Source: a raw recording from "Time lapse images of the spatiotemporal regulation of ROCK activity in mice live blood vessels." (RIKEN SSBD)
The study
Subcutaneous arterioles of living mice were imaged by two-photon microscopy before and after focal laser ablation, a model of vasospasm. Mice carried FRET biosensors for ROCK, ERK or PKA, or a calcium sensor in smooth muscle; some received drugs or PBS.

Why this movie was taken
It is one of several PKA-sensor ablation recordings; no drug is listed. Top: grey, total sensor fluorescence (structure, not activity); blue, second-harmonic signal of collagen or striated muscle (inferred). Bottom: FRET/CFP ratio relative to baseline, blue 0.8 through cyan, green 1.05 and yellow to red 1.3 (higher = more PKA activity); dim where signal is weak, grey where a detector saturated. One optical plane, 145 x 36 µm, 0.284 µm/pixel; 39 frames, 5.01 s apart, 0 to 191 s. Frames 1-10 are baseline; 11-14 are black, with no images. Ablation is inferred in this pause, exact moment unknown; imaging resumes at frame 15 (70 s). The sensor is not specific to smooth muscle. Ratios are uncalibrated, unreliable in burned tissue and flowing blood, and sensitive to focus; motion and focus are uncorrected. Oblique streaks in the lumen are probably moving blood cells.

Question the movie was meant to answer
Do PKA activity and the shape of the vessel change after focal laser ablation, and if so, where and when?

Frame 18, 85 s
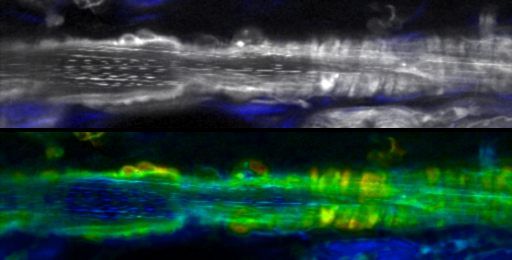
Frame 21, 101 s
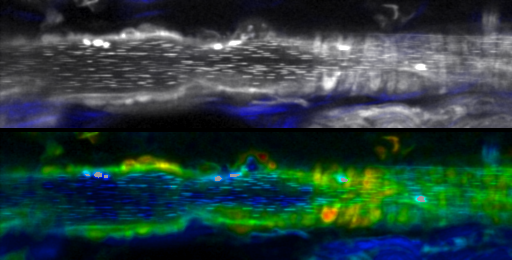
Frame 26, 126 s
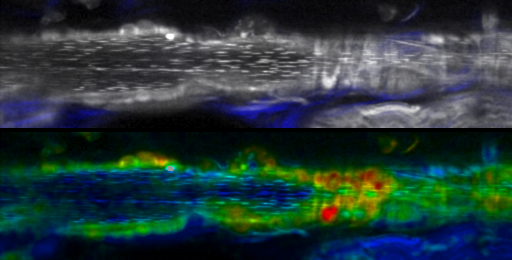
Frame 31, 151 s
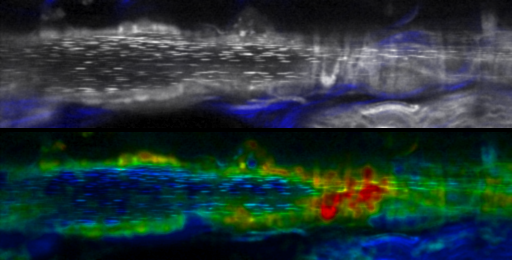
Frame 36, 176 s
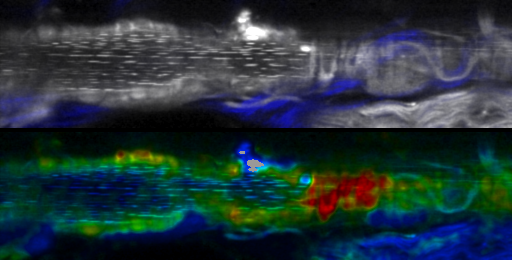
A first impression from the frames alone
A low-ratio, granular pocket marks the breach site about 75 s before the plug grows. Seen: from 85-90 s a small pocket of very low ratio sits inside the middle hump around a bright dot. By 101-116 s the hump's outline has broken into several dots, and the pocket stays until 161 s. The lasting mass then grows through this place from 166 s, with the same low ratio. Inference: the hump cell may have been fatally injured and fragmenting early, or a few platelets may already have been lodged in a small leak. The wound would then exist long before visible plugging, with a slow step such as failure of the cell remnant or loss of spasm triggering growth. The ratio is not a PKA readout here.

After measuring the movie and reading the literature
Small wall patch precedes the lasting clot
In one laser-injured small artery, a tiny patch of low sensor ratio stayed at one point of the wall for about 75 seconds before a lasting bright mass, probably a clot, grew over it; whether the patch was trapped platelets or injured cell, and whether it caused the clot, was not tested.

The tests that would settle cause (platelet label, membrane dye, plasma tracer, z-stack, laser position) cannot be run on this movie. What follows is one pocket and one plug in one vessel.

After focal laser injury a small artery constricts and reopens, and a bright mass finally grows at one spot on its upper wall. The first reader saw that a tiny low-ratio pocket had occupied this spot before. That is confirmed. It is visible from 86-91 s, detected in 15 of 15 frames 19-33, and in frames 24-33 stays within about a micrometre. It reads 0.82-0.89, while a dimmer rim reads 1.09-1.25 and a brighter dot 0.98-1.17, so weak signal or saturation does not explain it. The final mass covers it in 6 of 6 frames, as low-ratio area rises from 55 to 1100 px, without a shift of static tissue.

Several measurements limit the meaning. The pocket and mass share a ratio only at the lowest value the display gives, so this does not show shared material. Another stationary low patch lies in outside tissue in 10 of 10 frames. The pocket did not grow for 50 s. Its first appearance coincides with movement of the hump through the plane, so its onset is undated. The rise in dots is small.

Nor was the wait quiet. Large bright masses touched the hump base at 96 and 106 s and had gone by 116 s. I first read these as failed plugs of this wound, but bright bodies lined much of the upper wall at 91-111 s. They may have been passing or clinging anywhere along it.

In 2 of 3 other vessels a low-ratio deposit was at the wall from the first frame after ablation and grew in place, but it was already bright. In the third a low patch faded with no plug. The delay repeats in 0 of 3.

The most likely explanation is a residual deposit at a wall wound, probably platelets, beneath a later aggregate (about 0.5); injured cell material is a serious rival (about 0.3). Loss of spasm is not supported as trigger here.

The source paper was not found. The nearest work opened is a review stating that thrombi form through repeated growth and resolution, and citing PKA-sensor imaging of platelets (PMC7383902); local aggregates as starting points of a plug are known in punctured veins (PMC8445961). What is left as new is the timing and place of one small patch.

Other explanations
(a) Burned or dying hump cell with altered sensor or autofluorescence, about 0.3. For: dotted hump, no growth for 50 s, ratio unreliable in burned tissue. Against: the hump rim stays at high ratio in frames 21-33. SHG-like excess at the pocket is only 3-5 grey levels, which does not exclude autofluorescence in the CFP channel. It can coexist with platelets.
(b) Plane change, about 0.15. The first appearance coincides with hump movement, so the onset cannot be dated and '75 s' is only the observed lead. It does not explain persistence.
(c) Spill from saturated neighbours: possible in frames 19-23, not in 24-33 except near the passing body at frame 27, whose saturation does not reach the disk.
(d) Loss of spasm as trigger: not supported here, outer span beside the hump flat at 68-70 px in frames 22-34. In 007 regrowth coincides with widening (63 px at frame 18, 88 px at frame 39): 1 movie for, 1 against.
(e) Plug drifting into the plane: unlikely at frames 34-36, but growth from above or below the plane is not excluded.

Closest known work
PMC7383902 (nearest; passages opened): review of FRET-biosensor mice; cites Hiratsuka et al. for ERK and PKA in platelets during thrombus formation and says thrombus formation is the outcome of repeated growth and resolution phases. Same: biosensor mice and thrombi that grow and resolve. Differs: PKA activation in aggregates; no early low-ratio pocket described in the passages read. Hiratsuka's paper was not found and not read.
PMC8445961 (passages opened): punctured mouse jugular vein; local platelet aggregates start the thrombus and an extravascular cap closes the hole. Differs: vein, fixed electron microscopy, holes of about 190 um.
PMC5514131 (abstract only): prostacyclin destabilises platelet aggregates.
Left as new: only the timing and place of one small patch in one arteriole.

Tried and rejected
My first reading, that the masses at frames 20 and 22 were failed plugs of this wound, is weakened: bright bodies lined the upper wall widely. Shared ratio as proof of shared material: rejected, display floor. Repeated frames after ablation: none. Dome area unstable, not used. Dot count rises only slightly. In 004 and 008 the low-ratio count also catches lumen or saturated wall, including baseline. One-strip lumen width was noisy, replaced by outer span.
Processing: display gamma, spatial smoothing, hue-coded ratio and the colour floor could blur the pocket's edge and flatten its ratio; smoothing alone would not hold a low spot between brighter and dimmer high-ratio neighbours for 10 frames. The single plane is a real limit.

